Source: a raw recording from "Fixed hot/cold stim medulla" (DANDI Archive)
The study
The authors image live larval zebrafish while the water flowing past them is warmed and cooled, and ask how neurons of the medulla represent hot and cold. Optical planes were recorded one after another, each during its own run of the same roughly 18 min temperature sequence.

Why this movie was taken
It is one plane (index 15) of many from fish 85, 6 days old, nac -/-, Elavl3-H2B:GCaMP6s; it was not chosen for what it shows and may be uneventful. The indicator sits in neuronal nuclei, so each small spot is a nucleus that brightens when its neuron is active. One grey panel, 171 frames of 6.3 s (15 raw frames averaged), 0 to 1068 s; pixels 0.893 µm; excitation 950 nm. Approximate water temperature: 24.6 °C at start; 18.4 at 77 s; 25 at 101-135 s; 30.6 at 160 s; 33.9 at 214-223 s; 31.7 at 319 s; 18 at 413-506 s; 25 at 539-626 s; 32 at 661-734 s; 24.2 at 865 s; 18 at 920-969 s; 29 at 1006-1021 s; 25.2 at 1050 s; 30.3 at the end. Limits: averaging hides fast events, speckle is photon noise, smoothing 1.3 px, no motion or bleaching correction, focus may drift, contrast is fixed, the field may include neighbouring regions, and orientation may be rotated or mirrored.

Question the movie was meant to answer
Does the fluorescence of nuclei in this plane change with water temperature, and if so where and when?

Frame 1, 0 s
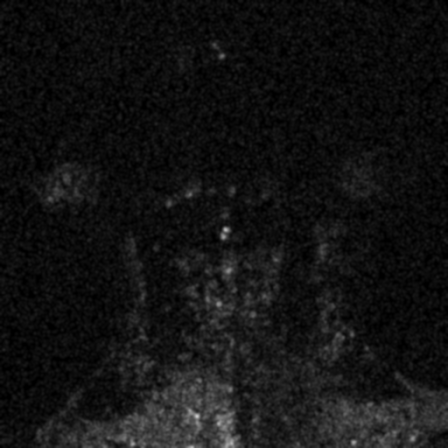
A larval zebrafish cannot set its own body temperature, so it must sense heating and cooling of the water and steer its swimming accordingly. Other work shows that trigeminal and other somatosensory neurons detect these changes and pass them to the medulla, where separate neurons respond to warmth, cold, or the change itself, and feed circuits that control swimming. Here the histone-tethered GCaMP6s reports calcium inside neuronal nuclei. Its signal decays with a time constant of about 3.5-4.1 s in other work [PMC8154985], so each 6 s frame can follow slow thermal responses. The run will cool and heat the fish repeatedly, testing whether any nucleus follows temperature reproducibly.

At 24.6 °C, before the first cooling, most neurons in this plane are at low signal. A loose column of dim nuclei straddles the midline of the ventral hindbrain, with a close pair of brighter nuclei on the midline just beyond its end. Sparser strips of cells flank it, and two faint lateral clusters are probably cranial sensory ganglia. The broad, grainy tissue at the opposite end is brighter, especially on one side of the midline, and may be partly autofluorescence or a tilted plane. In more dorsal planes of this fish the hindbrain tapers toward the spinal cord away from that end, so the broad tissue is rostral (rostral hindbrain, possibly reaching the midbrain) and the lateral clusters are caudal. A single frame cannot separate active nuclei from those with high expression, so this is the baseline.

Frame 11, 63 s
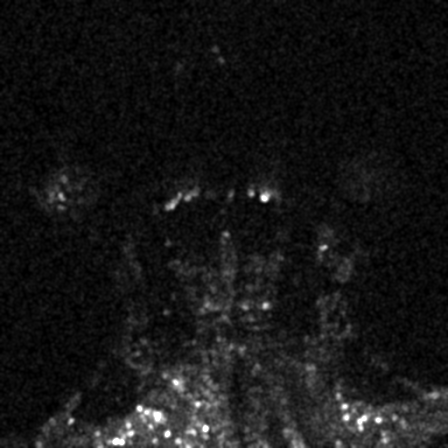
As the water cools toward 18.4 °C, scattered neurons raise their nuclear calcium, making this a candidate cold response. Cooling starts only at about 26 s, so the few nuclei near the midline of the broad tissue that brighten by 13 s come too early to be driven by it. Others then join on both sides from about 31 to 50 s, and many more are bright at 57-63 s. Such staggered recruitment could reflect different cold thresholds or spread through connected circuits. It also shows that this tissue contains responsive neurons, so its signal is not only autofluorescence.

Within the midline column, a short transverse row brightens gradually from about 31 s, and one nucleus in a lateral strip joins by 50 s. One ganglion-like cluster gains its first bright nuclei at 57-63 s, so sensory neurons outside the brain may be responding too. Other column nuclei stay dim, which argues against a uniform effect of cold on GCaMP.

The transverse arc beyond the column's caudal end lights by 13 s, also before cooling, just as the midline pair fades and the texture shifts, so settling focus probably explains that change; one arc nucleus later brightens further. Drift or spontaneous activity could also contribute to the surge at 57-63 s, so rewarming and the later coolings are the test.

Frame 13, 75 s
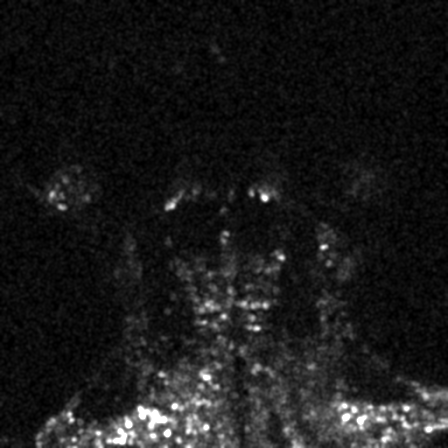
As the water nears its coldest point of this dip, neurons of the midline column are recruited into a bilateral population. The transverse row that began brightening earlier fills in on both sides of the midline. Shorter rows nearer the broad tissue emerge at 69 s and are clear by 75 s, and a nucleus at the column's lateral edge rises over the same frames. Shared thermal input or commissural connections could explain this matching across the midline; in other work, hindbrain neurons are often arranged in such repeating groups.

In the first ganglion-like cluster, at least five nuclei are now distinct and two are intense, having been dim before 57 s. If this is a cranial sensory ganglion, its neurons would supply the cold signal rather than relay it.

The broad tissue gains still more active nuclei, while the bright lateral-strip nucleus stays high. Part of the transverse arc dims, so the change is not a uniform gain. Texture in the lateral strips also shifts by 75 s, so slight focus drift may contribute, though the main row's steady rise in place favours activity. Reporter lag leaves open whether these neurons encode cold itself or cooling; rewarming should help separate them.

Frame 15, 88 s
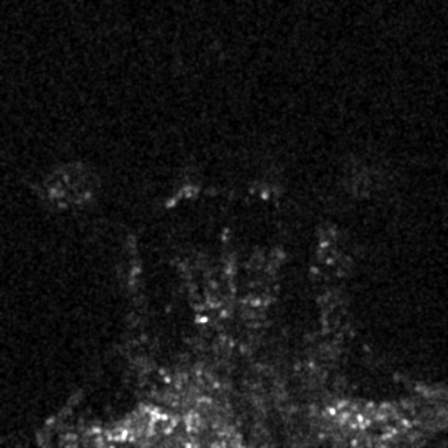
As rewarming begins just after the 77 s minimum, much of the cold-associated population falls back, as expected if its neurons are driven by cold or by falling temperature. The decline is staggered: one side of a shorter midline row has largely faded by 82 s, while the main transverse row holds until then and dims by 88 s. The broad tissue also loses much of its signal, mostly in that last step.

One neuron on the opposite side of the column does the reverse, brightening by 82 s and staying high. It may respond to warming or carry a delayed response, and it shows that the matched rows need not act in step.

The late drop also reaches the ganglion-like cluster, whose active nuclei fade with the central ones, as expected if it is part of the cold pathway. A roughly halved signal within one 6 s step is no faster than nuclear GCaMP6s decays once firing stops [PMC8154985], so this drop can be real deactivation. The tissue outline changes little in that step, although strip nuclei appear on both flanks, so a small focus shift may add to it. Repeat coolings must separate them.

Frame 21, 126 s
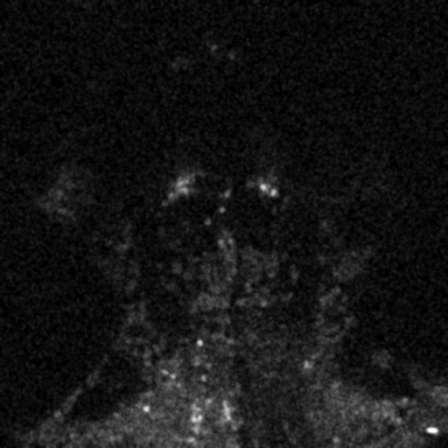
As the water recovers to 25 °C and holds there, the cold-associated population falls quiet. Neurons in the broad tissue and midline column dim progressively between 88 and 107 s, a pace compatible with slow nuclear calcium decay after cold or cooling drive ends. The neuron that brightened at the start of rewarming is much dimmer by 94 s and indistinct by 101 s, so it does not signal sustained warmth; a brief response to temperature change remains possible.

A different set then brightens at constant temperature: both sides of the transverse arc from about 113 s, nuclei near the midline of the broad tissue, and one nucleus between column and broad tissue by 126 s. They could carry delayed warming or spontaneous activity. However, new midline nuclei appear near the arc, the lateral ganglion-like cluster blurs and the flanking strips change outline, so the plane has probably shifted in depth. This weakens both the apparent deactivation and the arc's rise as evidence of thermal tuning.

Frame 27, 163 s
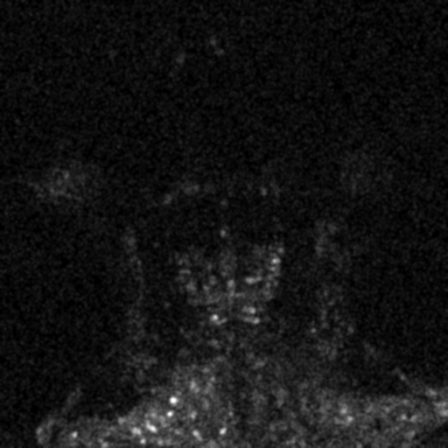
As the water climbs from 25 °C to about 30.6 °C, midline-column neurons become a candidate warming population. Small nuclei near the midline are distinct by 151 s. Short rows toward the broad tissue emerge on both sides by 157 s and brighten by 163 s, along with a chain of nuclei at one lateral edge of the column. Rows in a similar place also lit during cooling, but the bright nuclei do not coincide with those at 75 s, so this is more likely a separate warming group lying among the cold-responsive cells. A different depth in view could also change which nuclei appear.

The arc neurons do the opposite. They stay bright at 25 °C, one side weakening by 144 s and the other after 151 s, and both are nearly quiet by 163 s; warming might suppress them, though the arc was equally dim at 0 s in steady 24.6 °C water, at a partly similar focus.

A ring of nuclei in the broad tissue vanishes between 151 and 157 s, as the second lateral cluster reappears and the flanking strips change. Depth therefore probably shifted again, though the continued rise of the rows after 157 s favours some real activation.

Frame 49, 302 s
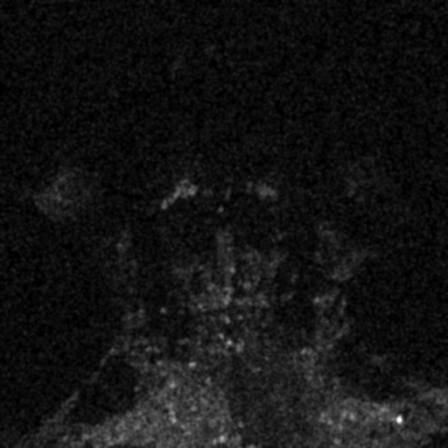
As the water is warmed a second time, from about 28.7 °C to its 34 °C peak, the same column neurons are recruited again, then fall quiet while it stays hot, so they signal warming rather than heat. The rows and edge chain fade by 188 s during the brief cooling after 160 s, return at 207 s, mainly on one side, and are brightest at 220 s on both sides, in much the same nuclei as at 163 s. They are dim again by 226-232 s although the water is still well above 31 °C.

Focus alternates with these events: outlines match at 163, 214 and 220 s, and again at 188 and 258-302 s, so depth probably follows water temperature. Focus cannot explain everything, however, because at matched depth the rows are weak at 214 s and strong one frame later.

In the broad tissue, a very bright neuron at 188 s is quiet by 258 s. One on the other side is weak at 188 s but strong from 258 to 302 s, possibly signalling sustained heat.

The arc recovers by 188 s, falls to its lowest at 213-226 s as warming repeats, and is bright again from about 240 to 302 s. Two dips with two warmings would fit suppression by warmth, but focus changed in step with both.

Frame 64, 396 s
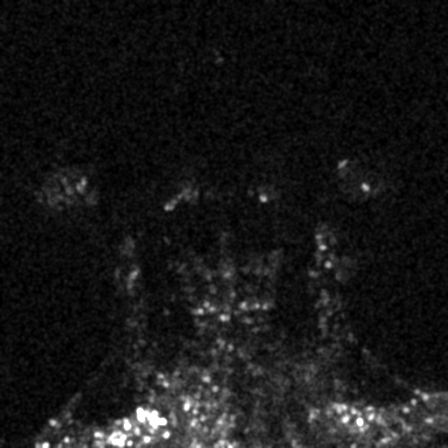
The second cooling, from about 32 °C toward 18 °C, again recruits neurons in the broad tissue and midline column, which strengthens the case for a repeatable cold or cooling response. In the broad tissue, isolated nuclei brighten by 352 s, clusters form by 364-377 s, and many are intensely active on both sides by 396 s. The earliest rise while the water is probably still near 27 °C, suggesting sensitivity to falling temperature; the later ones may need a colder threshold. The transverse row relights on both sides by 390-396 s, along with several strip nuclei.

The ganglion-like clusters join as well. Nuclei in the first become distinct from 364 s and strengthen through 396 s, and two light up in the second, which hardly responded to the first cooling. A cold response shared by both sides fits sensory neurons feeding the brain.

The sustained-heat candidate stays bright to 352 s and is gone by 364 s, as expected of a warm-driven neuron. A matched pair flanking the midline peaks around 333-352 s, then fades.

Tissue outlines drift gradually after 352 s, so depth contributes, yet the staged rise favours real activity. The 18 °C hold should separate cold from cooling.

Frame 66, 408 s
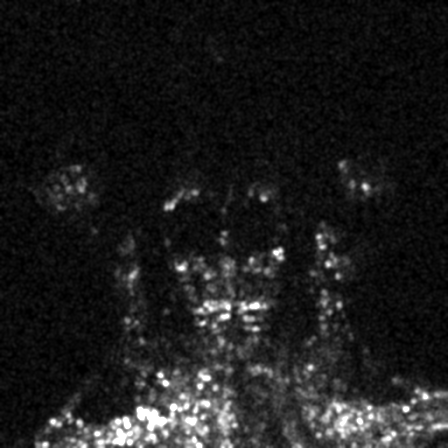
As the water reaches about 18 °C, the midline column is recruited much more strongly, and its order resembles the first cooling: the transverse row leads and the shorter rows toward the broad tissue follow. The row already active at 396 s strengthens modestly by 402 s, then nearly all of it brightens on both sides by 408 s. Two clusters at the column's opposite lateral edges, near its arc-facing end, also rise faintly at 402 s and strongly at 408 s. This bilateral repeat supports a cold- or cooling-linked drive, perhaps through shared thermal input. Swimming or arousal triggered by the cold could recruit the same neurons, and behaviour is not visible here.

The broad tissue gains more active nuclei on both sides while its brightest cluster stays high. Both ganglion-like clusters, the strips and the midline gain bright nuclei by 408 s too. The tissue's outlines change no more in this step than between other neighbouring frames, so the jump mostly reflects recruitment, with cells that were silent before coming into view because they fire.

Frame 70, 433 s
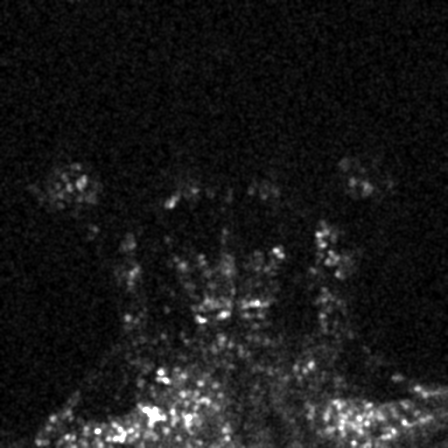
While the water is held near 18 °C, the column's response relaxes but does not end, as expected if some neurons signal cooling and others the cold itself. The transverse row fades gradually after about 415 s, more on one side of the midline, and the shorter row farthest toward the broad tissue is almost gone by 433 s. The paired lateral-edge clusters also separate: one declines steadily from 408 s while its partner stays bright. Adaptation, in the sensory input or the circuit, could cause this; the 20-30 s decline is too slow to be only the reporter decaying after a brief burst.

Other neurons sustain their signal: a near-midline nucleus in the next row, a pair at the edge of the broad tissue and that tissue's brightest cluster. One nucleus at the row's lateral end brightens by 421 s and stays high, so the cold does not simply dim every cell.

The first ganglion-like cluster also keeps several bright nuclei, so cold input probably continues. The arc, midline pair and second ganglion-like cluster dim, and slight depth drift may contribute. The rest of the hold will test persistence.

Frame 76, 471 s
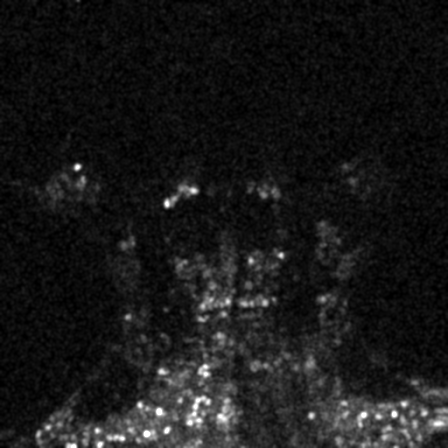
With the water held at 18 °C, the cold-linked population keeps adapting, so most of its response follows cooling or the onset of cold rather than cold itself. The transverse row, short rows, strip nuclei and broad tissue dim progressively from 433 to 465 s. Two neurons or clusters I listed as sustained no longer fit: the broad tissue's brightest cluster is largely gone by about 452 s, and the near-midline nucleus fades steadily. The surviving lateral-edge cluster and a curved chain of nuclei in the broad tissue last longer, making them better candidates for tonic cold signalling.

At 471 s, neurons of the row, column and broad tissue brighten together on both sides without a temperature change. Spontaneous arousal or a swim could drive this. The row and chain stay in place, the tissue outlines barely change and the ganglion-like cluster does not rise, so the burst is probably real and arises within the brain rather than from new cold input. One ganglion-like nucleus lights earlier, by 459 s, and stays bright, possibly responding late to cold.

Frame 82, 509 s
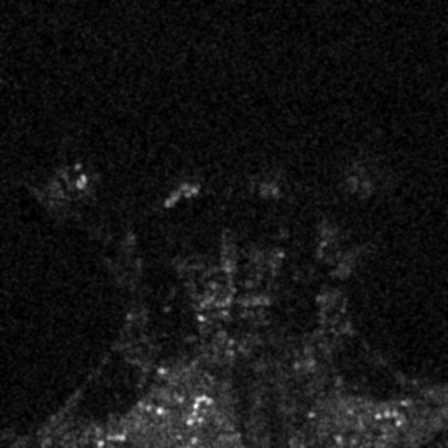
The burst that recruited row, column and broad tissue together at 471 s subsides while the water is still near 18 °C, so it was a passing episode, probably arousal or a swim, rather than a renewed response to cold. The row and broad tissue dim progressively on both sides, with about half of the signal left after 19 s. That is slower than the nuclear reporter itself decays [PMC8154985], so the neurons probably kept firing at a falling rate. The row brightens slightly again at 503 s, then falls.

Some neurons outlast the burst. The curved chain in the broad tissue remains active, and a nucleus beside the row stays bright through 496 s, both candidates for tonic cold signalling. The surviving lateral-edge nucleus also holds to 496 s, then fades by 503-509 s, around the end of the hold.

In the first ganglion-like cluster, the late-responding nucleus fades as its neighbour brightens from about 496 s. Such an exchange suggests separate activity, though slight drift could mimic it.

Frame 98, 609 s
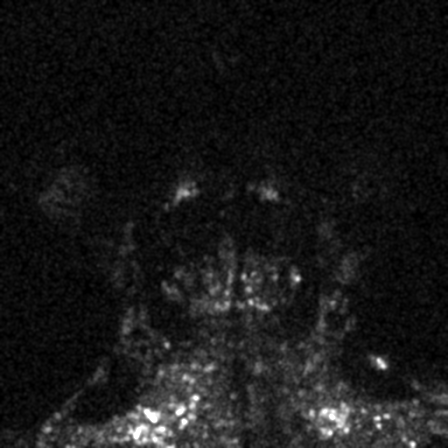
As the water rewarms from 18 to 25 °C, the cold-linked population falls quiet again, repeating its behaviour after the first cooling. The transverse row dims by 528 s, and the curved chain fades then and is gone by 540 s, as expected of a tonic cold signal. The first ganglion-like cluster loses its active nuclei by 528 s, the second time its activity has ended with rewarming, although focus also changes and may partly track temperature.

Activity then stays sparse during the 25 °C hold, apart from scattered nuclei and the arc, which remains bright on both sides.

By 609 s, with the temperature still steady, row, column, lateral edges and broad tissue brighten together on both sides. Many column nuclei were already faintly visible in the same places from 559-591 s, favouring real activity, although a bright cell at the broad tissue's margin disappears, so some shift is likely. The ganglion-like clusters stay dim. Like the 471 s burst, this probably reflects arousal or swimming. It shows that the row's level can become active without cold, but its pattern does not match the cold-evoked one and the depth differs, so these need not be the same cells.

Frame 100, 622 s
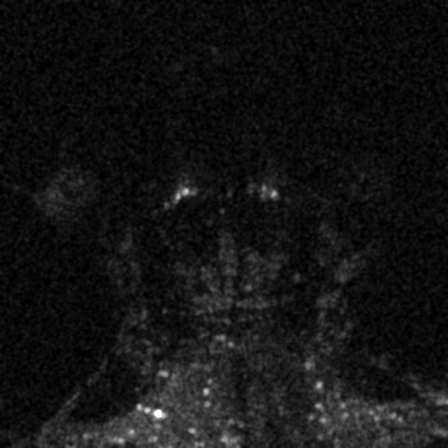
The second burst, at steady 25 °C, fades within about 13 s, so the joint recruitment of row, column and broad tissue was again a passing episode, not a lasting response to temperature. A brief arousal or swim remains the likeliest cause, though behaviour is not visible. The transverse row weakens by 616 s and is barely above its surroundings by 622 s. The bright lateral-edge nucleus on one side declines over the same two steps in place. Across the burst's nuclei, less than half of the signal is left after 6 s and almost none after 13 s, as expected of nuclear GCaMP6s decaying once firing has stopped [PMC8154985]; this burst ended much more abruptly than the one in the cold.

The opposite edge cluster is lost by 616 s and faint shorter rows emerge, so a slight depth change may add to the drop.

The arc neurons stay bright on both sides, which rules out a uniform loss of signal and suggests they are not driven by the burst. In the broad tissue, one bright nucleus persists and a short near-midline line of nuclei appears by 622 s; with focus changing, that is only tentative activity.

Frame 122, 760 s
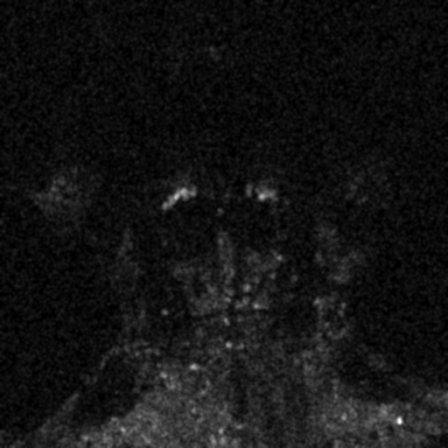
Midline-column neurons respond as the water warms from 25 toward 32 °C, then fall quiet during the warm hold, so they more likely signal warming than steady heat. At 647-653 s the short rows on both sides, the chain at one lateral edge and nuclei mainly on one side of the broad tissue are bright, closely matching the earlier warmings. By 660-666 s the rows and chain have largely faded, perhaps by adaptation.

At 722 s, with the water steady near 32 °C, a brief burst lights the transverse row, the edge chain, other column nuclei and paired groups in the broad tissue on both sides. Most of it is gone by 728 s. Its pattern resembles the 609 s burst more than the warming response, and the ganglion-like clusters stay dim, so arousal or swimming is a likelier cause than heat. The view also shifts in depth across these frames, as a movement of the fish might cause.

The arc dims by 653 s, is brighter by 691 s and strong on both sides at 760 s. It also dimmed in both earlier warmings, so suppression by warmth is possible, though focus changed in the same way each time.

One broad-tissue nucleus is bright at 716 and 760 s, but alternating depth leaves its heat tuning unsettled.

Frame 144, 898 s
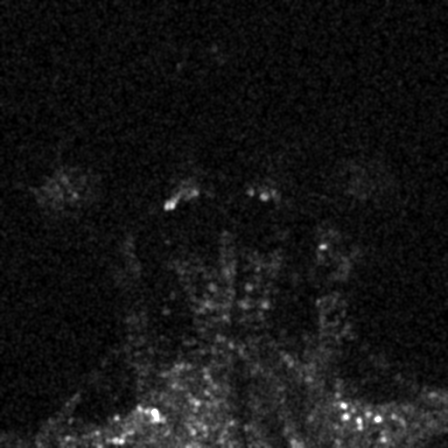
The third cooling again recruits neurons in the broad tissue and then the midline row, the strongest evidence so far for a reproducible cold or cooling response. From 785 to 854 s, as the water cools from 32 °C and then drifts near 24-25 °C, most of both populations stay quiet, although two nuclei in the first ganglion-like cluster, active in the second cold hold, brighten at 842-848 s. A few broad-tissue nuclei on each side are bright by 873 s, and many more are intense on both sides at 898 s, near 20 °C, with the row's paired nuclei and one strip nucleus. A pair flanking the midline, visible by 854 s, strengthens in place within a similar column outline, favouring activity over focus.

The late onset suggests a cold threshold, but cooling also speeds up after 865 s. In the second cooling, which fell continuously from 32 °C, neurons rose while the water was probably still warmer, so rate or starting temperature may matter too.

The broad-tissue nucleus bright during the warm hold persists at 785 s, weakens by 804 s and is gone by 829 s, strengthening its case as heat-driven. The arc stays bright on one side throughout, so it does not simply follow temperature.

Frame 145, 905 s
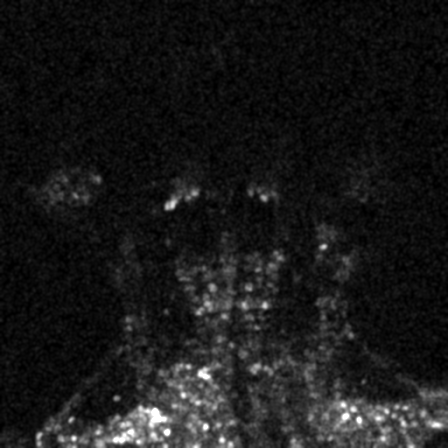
Cold drive is now recruiting the wider population as the water nears about 20 °C on its way to 18 °C, in the same order as before. In the midline column, the paired nuclei and transverse row already visible at 898 s brighten in place on both sides, a shorter row toward the broad tissue emerges, and a lateral-edge cluster lights at the arc-facing end, as it did at 408 s. Many more broad-tissue neurons become active, including an intense cluster near the midline with a weaker partner group across it. This third repeat makes chance bursts a poor explanation, though cold-triggered arousal or swimming could still recruit these cells.

The arc dims slightly on one side and the bright strip nucleus barely changes, so gain has not risen uniformly. In the first ganglion-like cluster, nuclei become distinct again, as in both earlier coolings, which supports a recurring cold response there. The tissue's thin margins also appear, but its outline otherwise changes no more than usual between frames, so focus is probably a minor part of this step.

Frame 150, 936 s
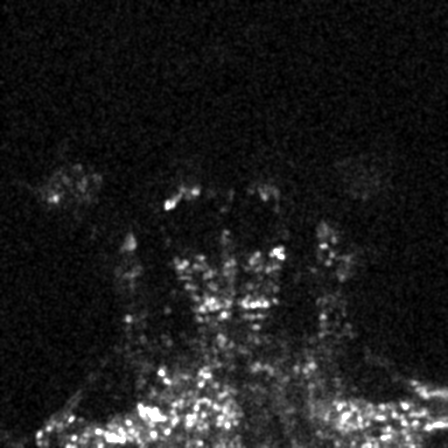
While the water is held at 18 °C from about 920 s, neurons in the column and broad tissue stay active or are recruited further, supporting a cold signal beyond cooling itself. On one side of the midline, the transverse row fills in by 917 s and holds through 930 s. A near-midline nucleus in the next row and a compact lateral-edge pair also stay bright, as does the broad tissue's curved chain, again a candidate for tonic cold signalling. Two nuclei at that tissue's edge appear by 917 s and persist.

The first ganglion-like cluster responds for a third time: one nucleus becomes intense from 924 s and several neighbours are distinct by 930 s. The brightest are not those that led in the earlier coolings, so either membership varies or a different layer is in view.

At 936 s, both halves of the row, the shorter rows, both lateral edges and the strips brighten together without a temperature change, resembling the 471 s burst. Arousal or swimming could drive this. The near-midline broad-tissue cluster, lost by 917 s, reappears in the same step; outlines barely change, so this is probably activity rather than depth.

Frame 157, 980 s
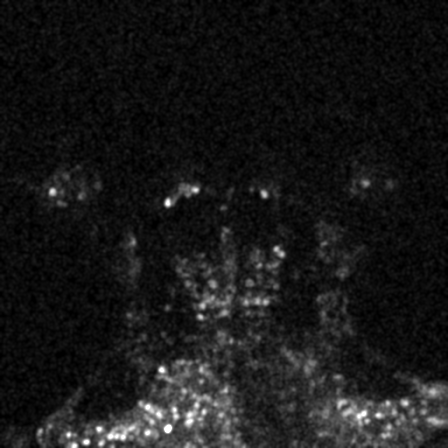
The burst at 936 s subsides slowly, then neurons of the column are recruited again before the 18 °C hold ends at about 969 s, so cold may favour repeated arousal or swimming on top of any steady cold signal. The transverse row and its neighbours dim in place on both sides through 955 s. That decline is much slower than the reporter's own decay, so firing probably continued at a falling rate, before the neurons brighten together by 967 s in nearly the same pattern. The lateral-edge pair stays bright throughout to 974 s, making it a better tonic cold candidate than the row. One strip cluster instead stays active at 942-955 s and fades by 967 s.

As rewarming begins, with the water only just above 19 °C, row, lateral-edge pair and broad tissue all weaken by 980 s, repeating the earlier cold offsets. The drop happens with outlines unchanged and at a pace the reporter can follow, so it is probably real deactivation. Against this trend, one broad-tissue nucleus already bright by 967 s stays intense, and nuclei in both ganglion-like clusters brighten at 974-980 s. Since the water is still cold, these may be late cold responses or reactions to the first warming.

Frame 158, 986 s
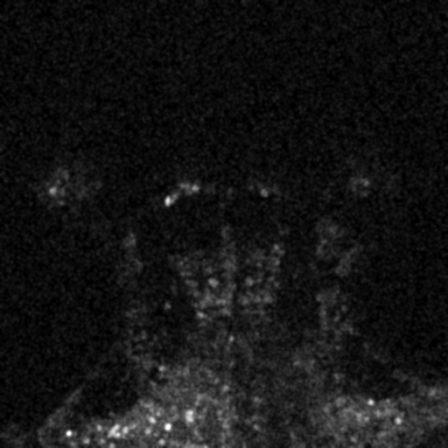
The cold-linked population shuts down as the water warms quickly through the low 20s °C, the third time its activity has ended with rewarming. In the midline column, the transverse row sinks close to its surroundings on both sides. The lateral-edge pair, bright throughout the 18 °C hold, also drops sharply, as expected of tonic cold neurons losing their drive. Most active nuclei in the broad tissue fade too, including the one at its margin.

The two larger nuclei flanking the midline barely change and the outlines shift no more than usual, so the row's loss is probably mostly real. The pair's fall within 6 s is about what nuclear GCaMP6s decay allows when firing stops [PMC8154985].

The ganglion-like nuclei dim despite continued warming, weakening my suggestion of a warming response there and fitting cold input that ends. One intense broad-tissue nucleus persists, making it the better warming candidate, although it was already bright before rewarming began.

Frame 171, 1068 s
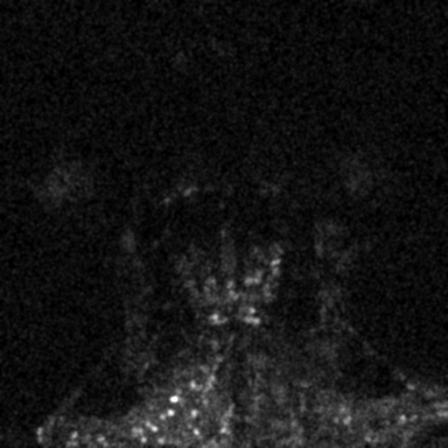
Neurons of the midline column respond to both warmings that close the run, so they probably signal the rate or onset of warming whatever the starting temperature. During the fast rise from 18 to 29 °C, a row of nuclei, the chain at one lateral edge and grouped nuclei on both sides of the broad tissue brighten from 999 s and peak at 1005 s, with the column pattern resembling 647 s. They are dim at 1011 s although the water stays near 29 °C. As the water then warms from about 25 to 30 °C, the short rows on both sides, the chain and many broad-tissue nuclei, mostly on one side, are bright at 1068 s, in much the same nuclei as at 163, 220 and 653 s. Focus jumps in that last step, but a similar depth at 1011 s showed dim rows, so focus or steady warmth alone does not explain their rise. An arousal burst remains possible.

Between these warmings, cooling from 29 to 25 °C left the cold-linked population and the ganglion-like clusters quiet through 1055 s, favouring a cold threshold over sensitivity to any temperature fall.

The arc is weak at 1011 and 1068 s but bright between, which fits either suppression by warmth or alternating depth. The broad-tissue warming candidate is no longer identifiable by 1030 s, weakening that reading.

